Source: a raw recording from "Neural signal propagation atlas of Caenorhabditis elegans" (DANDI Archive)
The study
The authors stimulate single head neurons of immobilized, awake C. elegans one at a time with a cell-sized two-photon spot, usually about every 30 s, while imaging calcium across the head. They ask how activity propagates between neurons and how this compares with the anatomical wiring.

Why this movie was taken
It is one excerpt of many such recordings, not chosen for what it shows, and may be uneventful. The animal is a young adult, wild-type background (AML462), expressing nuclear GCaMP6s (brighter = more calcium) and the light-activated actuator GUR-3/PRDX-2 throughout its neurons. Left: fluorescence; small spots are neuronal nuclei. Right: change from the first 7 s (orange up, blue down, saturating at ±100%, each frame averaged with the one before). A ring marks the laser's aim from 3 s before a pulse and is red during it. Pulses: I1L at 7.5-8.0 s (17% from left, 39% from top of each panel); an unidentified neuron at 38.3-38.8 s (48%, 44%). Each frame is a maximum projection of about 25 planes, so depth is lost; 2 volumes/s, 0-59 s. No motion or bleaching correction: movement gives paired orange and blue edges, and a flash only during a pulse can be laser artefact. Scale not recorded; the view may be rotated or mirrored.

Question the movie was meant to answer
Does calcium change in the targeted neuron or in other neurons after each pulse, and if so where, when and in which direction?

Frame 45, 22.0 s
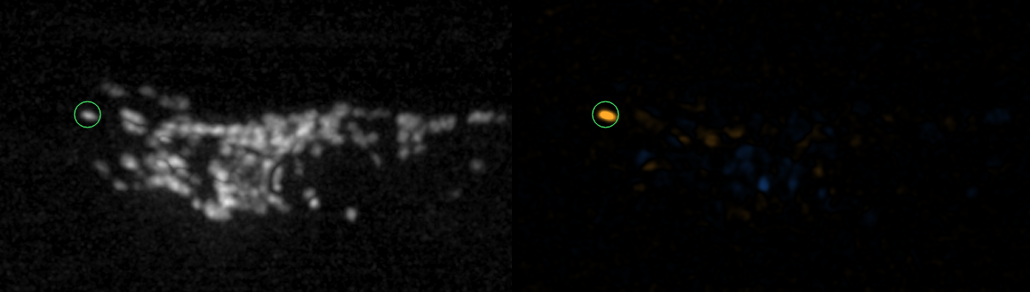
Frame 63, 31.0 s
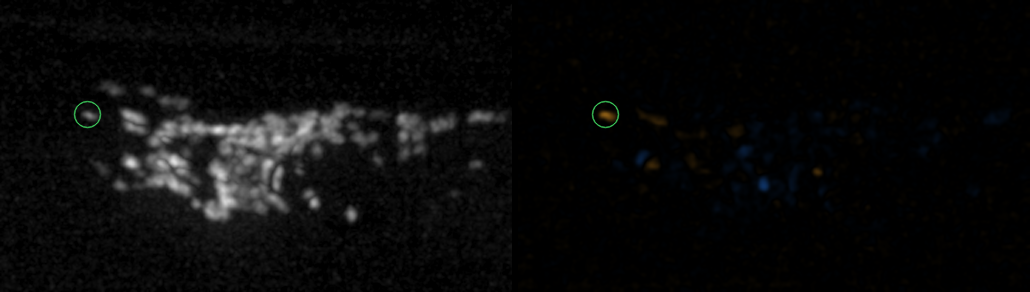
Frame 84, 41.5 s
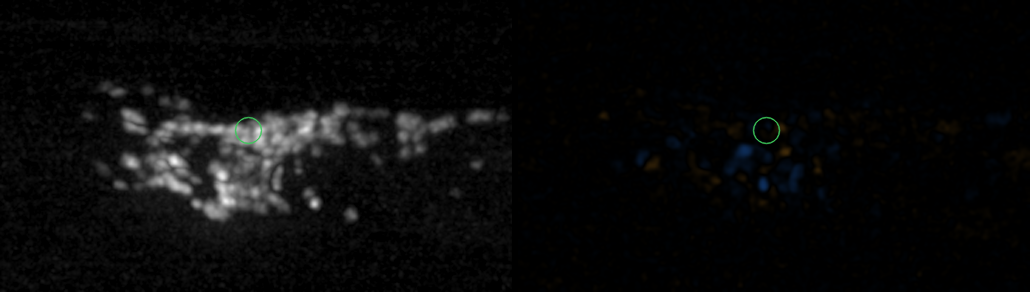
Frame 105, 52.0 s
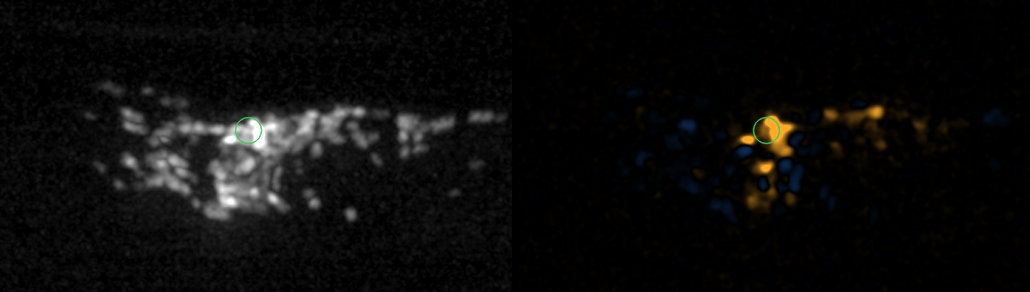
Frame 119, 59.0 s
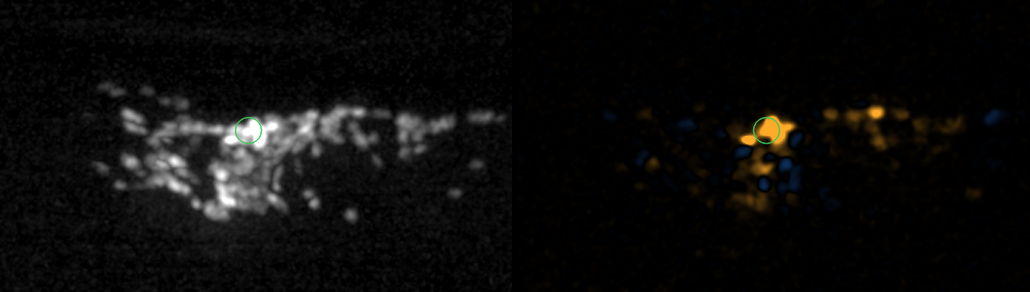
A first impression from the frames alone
The posterior row joins the central neurons in a sustained elevation that resembles a motor-command state switch. Seen: several discrete nuclei of the row begin to rise at about 43.5-46 s, grow over several seconds, and stay high to the end, strongest in one nucleus that plateaus, while intervening and farther cells change little. Nothing comparable followed I1L. Known from other work: immobilized worms switch spontaneously between brain-wide states that encode forward and reverse commands, in which command interneurons and selected cord motor neurons rise together. Inference: the pulse may have tipped the network into such a state, so that much of the apparent propagation is a state switch and not a chain of connections. Identities are unknown and one coincidence cannot establish cause.

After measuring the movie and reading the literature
Some ventral-row neurons join a central rise
Seconds after a laser pulse aimed at one neuron in an immobilized worm's head, 18 of 85 bright spots rose together, including 6 of 23 in the posterior row, and most stayed bright; this resembles a known slow switch of movement-command state, but one event with unnamed cells cannot show that it was one or that the pulse caused it.

The decisive tests cannot be run here: naming the cells, finding the same ensemble elsewhere in the full recording, repeating the target, and counting switches without pulses. So the state-switch reading stays a resemblance.

Seen. After a pulse at 38.3 s, 18 of 85 detectable peaks rose and 3 fell. The risers include 11 of 29 in the centre and 6 of 23 in the posterior row, but 0 of 26 anteriorly. The same measure finds 1 of 85 after I1L, although I1L itself responded strongly, and 0 of 85 in a no-pulse window. All 6 row risers hold their gain to the end; 7 of 11 central ones do, while 4 decay. The strongest row nucleus gains 226%. Row and centre start together, medians 41.8 and 41.5 s, p=0.52, earlier than the eye suggests and without a resolvable wave.

Could the processing have made it? Frame averaging in the right panel smears time by half a second, but I measured the left panel. Maximum projection hides depth and merges cells, so peaks may not be single cells and overlapping nuclei can mask falls. Clipping flattens part of the central plateau, not the row. The excerpt ends at 59 s, so how long the state lasts is unknown. Shifts are below 0.4 px at sampled frames and the row changes are focal, so drift and haze do not produce them.

Interpretation. Work on immobilized worms shows forward and reverse command states extending into the cord, with slow rises and plateaus in retrovesicular B neurons (PMC7014571). Here the slow joint rise and plateau fit. Before the pulse, row and central risers already covaried (0.67; matched non-risers 0.29, 95% 0.00-0.54), consistent with one ensemble but post hoc and open to shared optics. Against it: 67 of 85 peaks do not rise, only 3 fall, some risers decay, single pairs are inconsistent, and no return is seen.

Cause. Onsets lag the pulse by about as much as I1L lagged its own (2.3 s), so ordinary spread of signal is a live rival. A spontaneous transition would begin within 4 s of a pulse about 13% of the time (inference), and movie 276 shows a smaller unstimulated change including row nuclei. No other movie of five shows an event this large.

The source passages read do not report it. What remains new is one association in one worm.

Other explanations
1. Spread of signal from the stimulated neuron without a state switch, about 35%. For: peaks near the aim start at 40.7-42.3 s, lags of 2.4-4 s, similar to I1L's 2.3 s; most of the brain is unchanged. Against: nuclei 38 px away start as early as those near the aim (39.8 [39.1-40.5] s), and row and centre have the same median onset, so no travelling order is resolved at 2 volumes/s.
2. Spontaneous transition coinciding with the pulse: half of the state reading. For: unstimulated smaller change in 276; such cycles are spontaneous in immobilized worms; a 4 s post-pulse window covers about 13% of a 30 s interval (inference). Against: none in the preceding 38 s.
3. Off-target two-photon excitation, about 10% for the centre. Cannot directly reach row peaks 66-156 px away; the source reports little response in close neighbours.
4. Motion, focus, haze, saturation or laser artefact: about 3% for the row. Depth is lost, so a z-shift in a few cells is not fully excluded, but a central and row rise without matching falls in 85 peaks makes it unlikely. Shared optical fluctuation could inflate the pre-pulse correlation.

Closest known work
Nearest: PMC7014571 (opened, passages). Same: immobilized worm, slow rise and plateau, head and cord together. Differs: there cells are named and cycles spontaneous, here one event follows a single-cell-targeted pulse. What is left as new is only that one association, in one event, unproved as cause.
PMC10632145 (opened, passages): same data; pairwise responses, state named as source of variability.
PMC6624016 (opened, passages): models command cycles from immobilized head recordings; no pulses.
PMC13661047 (opened, passages): command clusters respond to bacterial stimuli after tens of seconds; sensory stimuli.
PMC11228852 (opened, passages): same stimulation method, other strain; no state switch in passages seen.
Kato et al. 2015 was not found by search; known here through these papers.

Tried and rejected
Row lags centre: rejected, p=0.52. Row and centre uncoupled before the pulse (my first reading from noisy pairs): revised by group means in checks, with shared optics not excluded. Duplicate frames, drift, haze and clipping as cause: rejected for the row. First comparison of other movies was spoiled by odd/even frame alternation in 264 and 174; redone with paired frames and trend correction. Onset script failed, rerun. A weak fit with onset 36 s at (404,138) has CI 32-40 s, so a start before the pulse there is not excluded, though it fails the step criterion in a check. Choosing forward or reverse: rejected, cells unnamed. Searches for single-neuron stimulation triggering a command-state change under whole-brain imaging found no direct match.

